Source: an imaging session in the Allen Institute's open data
# In their first hour with new pictures, VIP cells fire less to the pictures, and more of them fire in the blanks

A mouse trained on one set of photographs was shown eight it had never seen. For the first few minutes, most of the VIP interneurons recorded in its primary visual cortex fired to flash after flash. Half an hour later they had lost about six-sevenths of that response, though part returned at the end. Meanwhile, more and more of them had begun to fire when the screen was blank. Activity in the blanks is usually described as a mark of long-familiar pictures, and as indifferent to which picture is being shown. Here it spread within the first hour, and it was more than twice as strong after three particular pictures as after the other five.

These observations come from 13 cells in one mouse, with no familiar pictures for comparison. They show what this circuit can do, and leave open how often it does so.

## The circuit and the experiment

VIP cells are inhibitory neurons named for the vasoactive intestinal peptide they make. Their main targets are somatostatin cells, which inhibit the dendrites of excitatory pyramidal neurons. An active VIP cell therefore tends to release pyramidal cells from inhibition. Somatostatin cells inhibit VIP cells in return, and strong, high-contrast stimuli often suppress VIP cells (eLife 2020, PMC7591255). The timing of VIP firing probably helps decide when the cortex is most open to input.

Experience changes that timing. In the task used here, new pictures drive VIP cells. Familiar pictures suppress them, and their activity instead climbs, or ramps, during the blank between pictures (Garrett and colleagues, eLife 2020, PMC7043888). That contrast was drawn between whole sessions. This recording follows the first hour of the passage from new to familiar.

The cells lay 175 micrometres deep, in layer 2/3 of an adult female mouse, and carried the calcium indicator GCaMP6f. A picture flashed for 250 milliseconds, followed by 500 milliseconds of grey. It repeated in a series, typically of 13 flashes, and then changed. Licking after a change earned water. The hour held 284 changes and 195 omissions, in which a flash was skipped. Five minutes of plain grey came before and after.

The mouse worked for about 22 minutes, catching 36 of 65 test changes and often licking too early. It then all but stopped, catching 1 of 214. It stayed active, running for 91% of the hour, and its pupil widened steadily by about 40%.

Response sizes below are rises in fluorescence, as a percentage of the resting level. That level includes a large background, so ratios mean more than absolute values. "Inferred firing" is an estimate that discounts the slow decay of the calcium signal.

## Two groups of VIP cells take turns

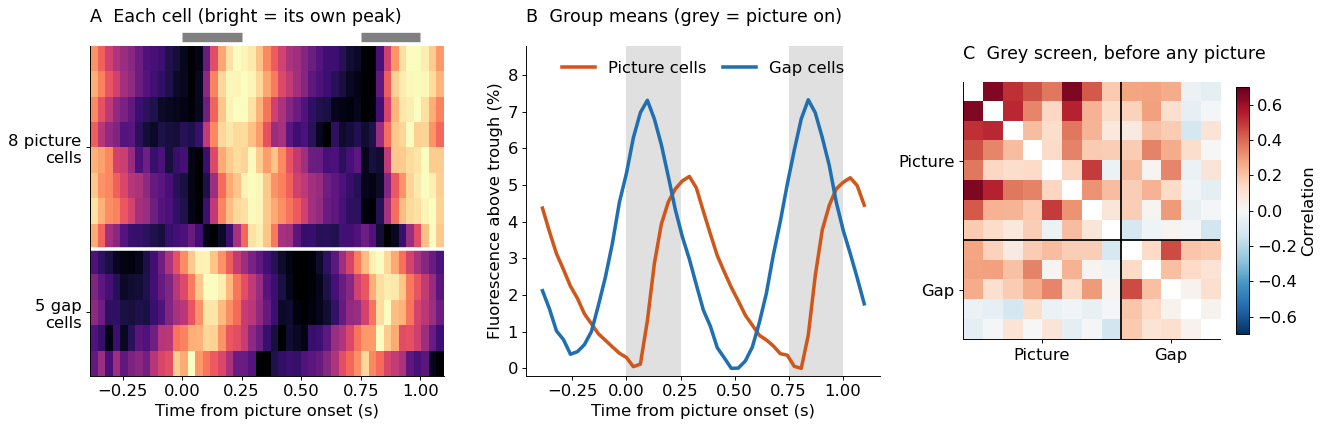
All 13 cells followed the rhythm of the flashes more closely than shuffled timing would allow, but in two different phases (panels A and B). Eight, here called picture cells, were excited by the flash. As a group they began to brighten 65 to 100 milliseconds after the picture appeared, and their inferred firing peaked at 160 to 230 milliseconds.

The other five, the gap cells, began to ramp about a quarter of a second before the next picture. Their inferred firing peaked between 130 milliseconds before its onset and 30 milliseconds after, too early for that picture to have caused it. Their fluorescence turned downward about 100 milliseconds into the flash, just as the picture cells took off. The two modes known from new and familiar pictures thus ran side by side, in neighbouring cells watching the same new pictures.

Part of this division existed before the first picture appeared (panel C). On the opening grey screen, pairs of picture cells fluctuated together with a mean correlation of 0.29. Pairs of gap cells averaged 0.16, and mixed pairs only 0.09. Random groupings rarely separated the pairs this well (p = 0.003). Across all 78 pairs, coupling on the grey screen predicted how strongly two cells later shared their flash-to-flash fluctuations (r = 0.68). This held after allowing for running, pupil size and brain movement. Distance between cells predicted nothing (r = 0.00 on the opening grey screen, −0.04 in the task).

The new pictures therefore seem to have recruited an existing ensemble, scattered among the other VIP cells. A plausible explanation is that picture cells share input from the same excitatory neurons, while gap cells are governed more by inhibition that arrives with each flash. The groups need not be fixed cell types. Only one gap cell ramped clearly in the first five minutes, and the two weakest picture cells moved their peak firing into the gap in the second half-hour.

## The response to new pictures fades in minutes

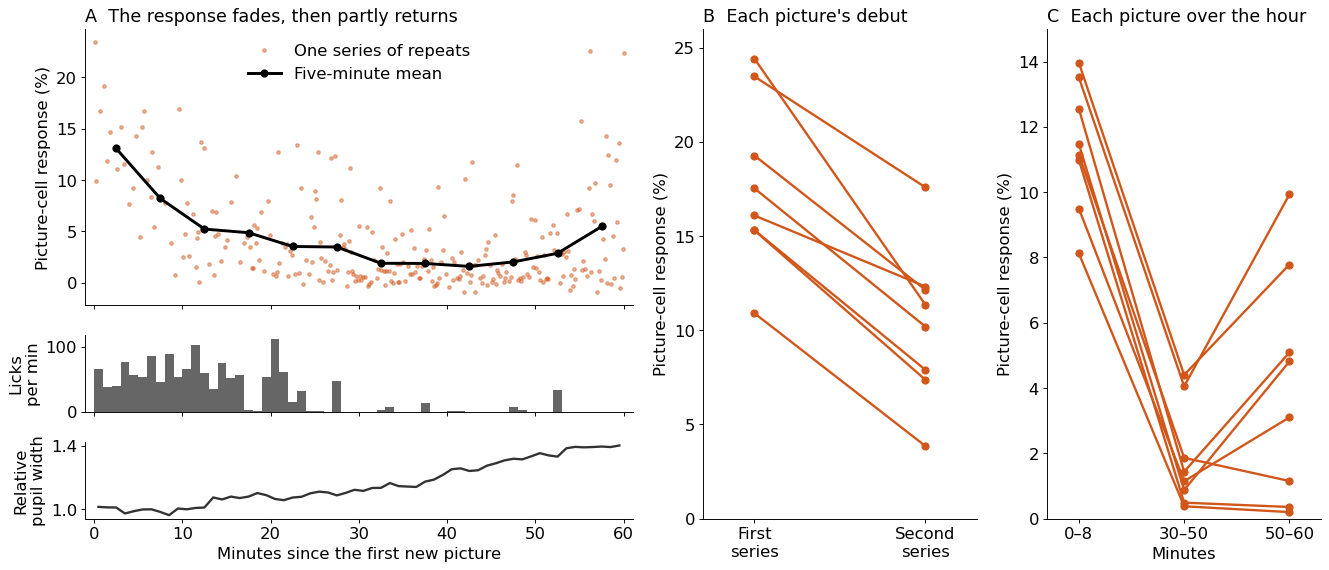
Picture cells rose by an average of 13.1% to each repeated flash in the first five minutes. By minutes 10 to 15 the response was 5.2%, and in minutes 30 to 50 it was 1.9% (panel A). All eight cells declined, and their inferred firing fell by about three-quarters. The decay had a time constant of roughly ten minutes, or about 85 flashes of each picture.

The earliest part of the loss was specific to the picture. Every one of the eight drove the cells less in its second series than in its first, with the average over the opening repeats falling from 17.8% to 10.3% (panel B; p = 0.008). The last three pictures made their debuts three to five and a half minutes into the task and still evoked 15 to 18%. Within the first seven minutes, a debut was worth about seven percentage points after allowing for the picture and the time elapsed (p = 0.02). General fatigue would not have spared the newcomers. Over the longer decline, however, clock time and number of exposures predicted the response about equally well.

Fading also made the cells more selective (panel C). In the first eight minutes every picture worked, with responses from 8 to 14%. In minutes 30 to 50, two pictures still evoked about 4%, while the weakest evoked 0.4%.

Quitting the task cannot explain most of the decline, which came while the mouse was still earning water. For flashes with no licking and matched running speed, the response fell from 14.2% to 1.9%. The focus did drift, but most picture cells became brighter at rest, and correcting for this made the fall steeper.

One result does not fit a simple story of growing familiarity. In the last five minutes the response recovered to 5.5%, although the mouse had not gone back to work. Five of the eight pictures shared in the recovery, and the best two regained most of their opening strength. Picture cells were also about one and a half times as active on the closing grey screen as on the opening one, after correction for drift. Their excitability seems to have risen late in the session, when the pupil was widest.

A likely account has two parts: a picture-specific weakening of the excitation that reaches VIP cells, and a slower gain set by the animal's state. In network models, inhibition that strengthens onto repeatedly active pyramidal cells produces this kind of specific fading (eLife 2021, PMC8516419). VIP cells could inherit it from those neurons, though no synapses were measured here.

## A change stands out more as the repeats fade

In the first five minutes, picture cells responded about equally to a change of picture and to the repeats a few seconds later: 17.4% against 17.5%. That rests on 11 changes, all rewarded, and could hide a difference of four points; the repeats just before them evoked 13%. After minute 22, a change evoked 6.6% and the repeats 3.2%, over 215 changes. The whole drop occurred between the first flash and the second. Some of this contrast arises because repeats ride on the decaying calcium of earlier flashes. In inferred firing the late advantage was about a third and not statistically secure (p = 0.1).

This response did not report the animal's decision. It persisted when the mouse ignored nearly every change. While the mouse was working, caught and missed changes evoked similar responses, 11.5% and 12.6%. The probable source is short-lived adaptation in the visual pathway, which a different picture escapes.

## Firing in the blanks spreads through the population

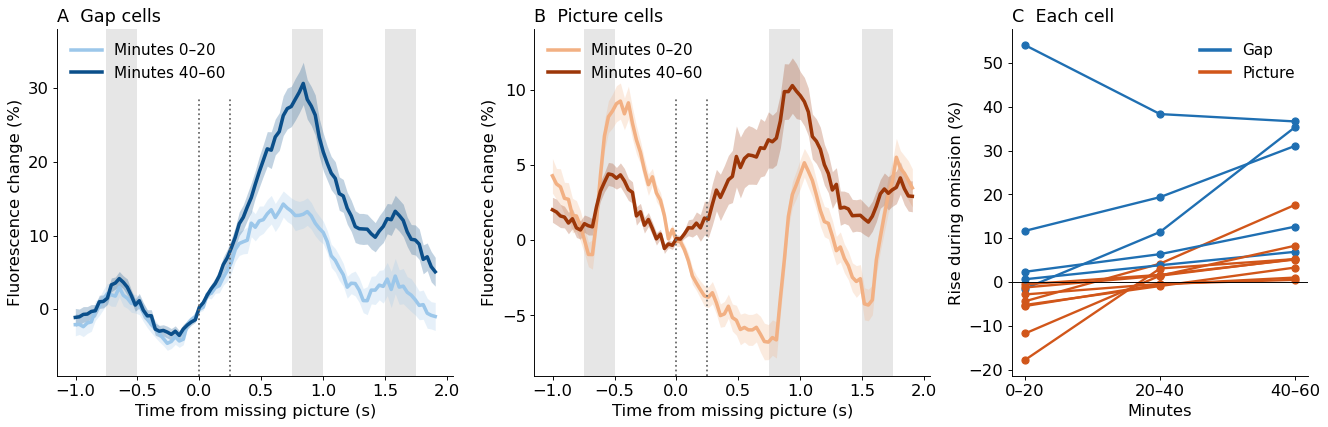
When a flash was skipped (dotted lines), gap cells kept climbing, and stayed high until the next real picture cut them off (panel A). Averaged over the hour, their slope barely changed at the moment the picture was due, from 27 percentage points per second just before to 32 just after, though late climbs steepened as they went. The omission response thus looks like the ordinary ramp left to continue. Electrical recordings in the same task also found ramps that pass unbroken through an omission (Science Advances 2025, PMC12094227).

What changed during the hour was how many cells took part. Three of the 13 rose reliably during omissions in the first 20 minutes, five in the middle 20, and nine in the last 20. The last period had more omissions; with equal numbers the count was typically seven. The gap cells' mean rise grew from 13.5% to 24.5%, and correction for focus drift did not reduce the growth. The strongest gap cell was an exception. It responded fully in the first ten minutes and weakened later, as its resting brightness halved (panel C). In ordinary gaps its decline offset the others' growth, and the mean ramp stayed near 3%.

Four of the late responders were picture cells. Early on, this group fell silent during an omission and its fluorescence drained away. Late in the hour it rose (panel B). At least one picture cell fired in 5 of 53 early omissions, and in 41 of 80 late ones. In the clearest case, a cell's picture response shrank from 9.4% to 2.7% while its omission signal went from a 4% fall to an 18% rise. A single VIP cell can therefore move from one mode towards the other within an hour.

Garrett and colleagues found omission responses in 6 to 20% of VIP cells with new pictures, and in 55% with familiar ones. Their criterion was different, but this small population covered a similar span in one sitting.

It is tempting to call this learning. The mouse already knew the rhythm and had met omissions in four earlier sessions, so any learning would concern the pictures. But pupil size tracked elapsed time almost perfectly (r = 0.96), and rising excitability could also push more cells over threshold in a long blank. Indeed, the cells whose omission response grew most also gained most activity between the opening and closing grey screens, where no picture was due (r = 0.85, but 0.3 to 0.6 after correction for drift). Familiarity and state may both contribute, and this session cannot apportion them.

## The ramp depends on which picture came before

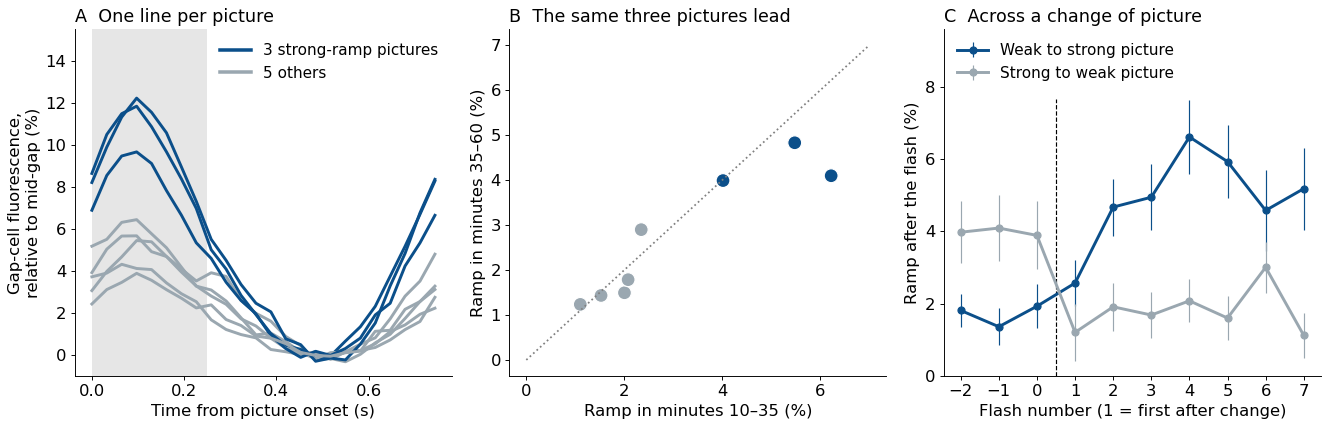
The grey gap was physically identical after every picture, yet gap cells treated it differently (panel A). After the first ten minutes, though not before, three pictures stood out, with a mean ramp of 4.8% over the second half of the gap. The other five were followed by 1.8%. In inferred firing the difference was nearly fivefold. The same three pictures led in minutes 10 to 35 and again in minutes 35 to 60 (panel B).

The strongest cell supplied 60% of the mean ramp, but four of the five gap cells showed this dependence individually (each p < 0.001 against shuffled picture labels). They largely agreed on the ranking, with correlations of 0.59 to 0.90. The fifth leaned weakly the other way. The difference lasted into omissions, when gap cells rose by 27% after the strong-ramp pictures and 16% after the rest (p = 0.003).

Allowing for running, licking, pupil size, eye position and brain movement left the effect intact. In the tissue surrounding the cells it was only 3% as large. Nor was it a copy of the picture cells' preference. The two groups' rankings were essentially unrelated (r = −0.22 across eight pictures), and the two pictures that best drove picture cells left weak ramps.

This was unexpected. A study of this task with familiar pictures describes VIP omission responses as carrying no information about picture identity (iScience 2025, PMC11787536). The electrical study cited above likewise found no picture selectivity in its stimulus-suppressed neurons. There may be no deep conflict, because the gap cells here mostly rose and fell together. Their shared ramp divides the pictures into roughly two classes, and says little about which of the eight was shown.

After the mouse had stopped working, the ramp also carried a few seconds of history, mostly in the strongest cell (panel C). When a strong-ramp picture gave way to a weak one, the ramp collapsed after a single flash, from 3.9% to 1.2%. In the opposite direction it lagged. It was 2.6% after the first flash, nearly 5% after the second, and averaged 4.8% over the fourth to ninth (58 changes, p = 0.007). Inferred firing took about four flashes to build. When one strong-ramp picture replaced another, the first ramp was already 5.3% (23 changes). That head start was uncertain in fluorescence (p = 0.1) but clearer in inferred firing (p = 0.02).

Such transfer between different pictures would argue against a ramp that predicts one specific image. A simpler guess is that each flash both inhibits gap cells, perhaps through somatostatin cells, and leaves behind a slower excitation that accumulates over repeats. The ramp would emerge as the inhibition wears off. Pictures would differ in the balance they strike, perhaps through the contrast falling on this patch of the visual field. The pictures themselves were not available to test that idea.

## Running speed mattered little, but activity fell when the mouse stopped to lick

VIP cells are well known for becoming active with locomotion. In this almost constantly running mouse, moment-to-moment speed explained very little: correlations during the task ranged from −0.04 to 0.10. After minute 22, and away from licks, picture responses were the same below and above 15 centimetres per second (3.0% and 2.9%). Gap cells were more sensitive, ramping by 1.9% at low speed and 3.1% at high speed. The locomotion signal may simply have been near its ceiling for most of the hour.

The clearest behavioural effect came when the mouse caught a change and stopped to drink. Its speed fell from 29 to 2 centimetres per second. The picture cells' response to the next flash vanished, from 7.2% before the change to 0.0%, and took about three seconds to return. On average, all 13 cells sat below their pre-change level 1.5 to 3 seconds after the change. Reward activates VIP cells across much of the cortex in other tasks (eLife 2022, PMC9683790), but no sustained activation appeared here.

The dip did not need water. In the first 22 minutes, repeats evoked 8.3% during running, 2.7% during rewarded stops and 2.9% during stops to lick in vain. Later pauses without licking left the response nearly intact (2.7% against 3.0%). Losing the drive from locomotion may contribute, but the dip seems tied to the switch from running to licking.

## What this suggests about the circuit

If these cells disinhibit pyramidal neurons as VIP cells generally do, the timing of that release changed markedly within the hour. At first it would have come during every new picture, when greater excitability could help the cortex store it. Within about half an hour the balance would have tipped towards the blanks, mainly because the picture response shrank. The release in each blank would have depended on the preceding picture.

That consequence is an inference, since neither somatostatin nor pyramidal cells were recorded. The measurements themselves show that a VIP cell's response to new pictures can fall by more than half in ten to fifteen minutes. An average over a whole session with new pictures blends at least two quite different states of the same cells.

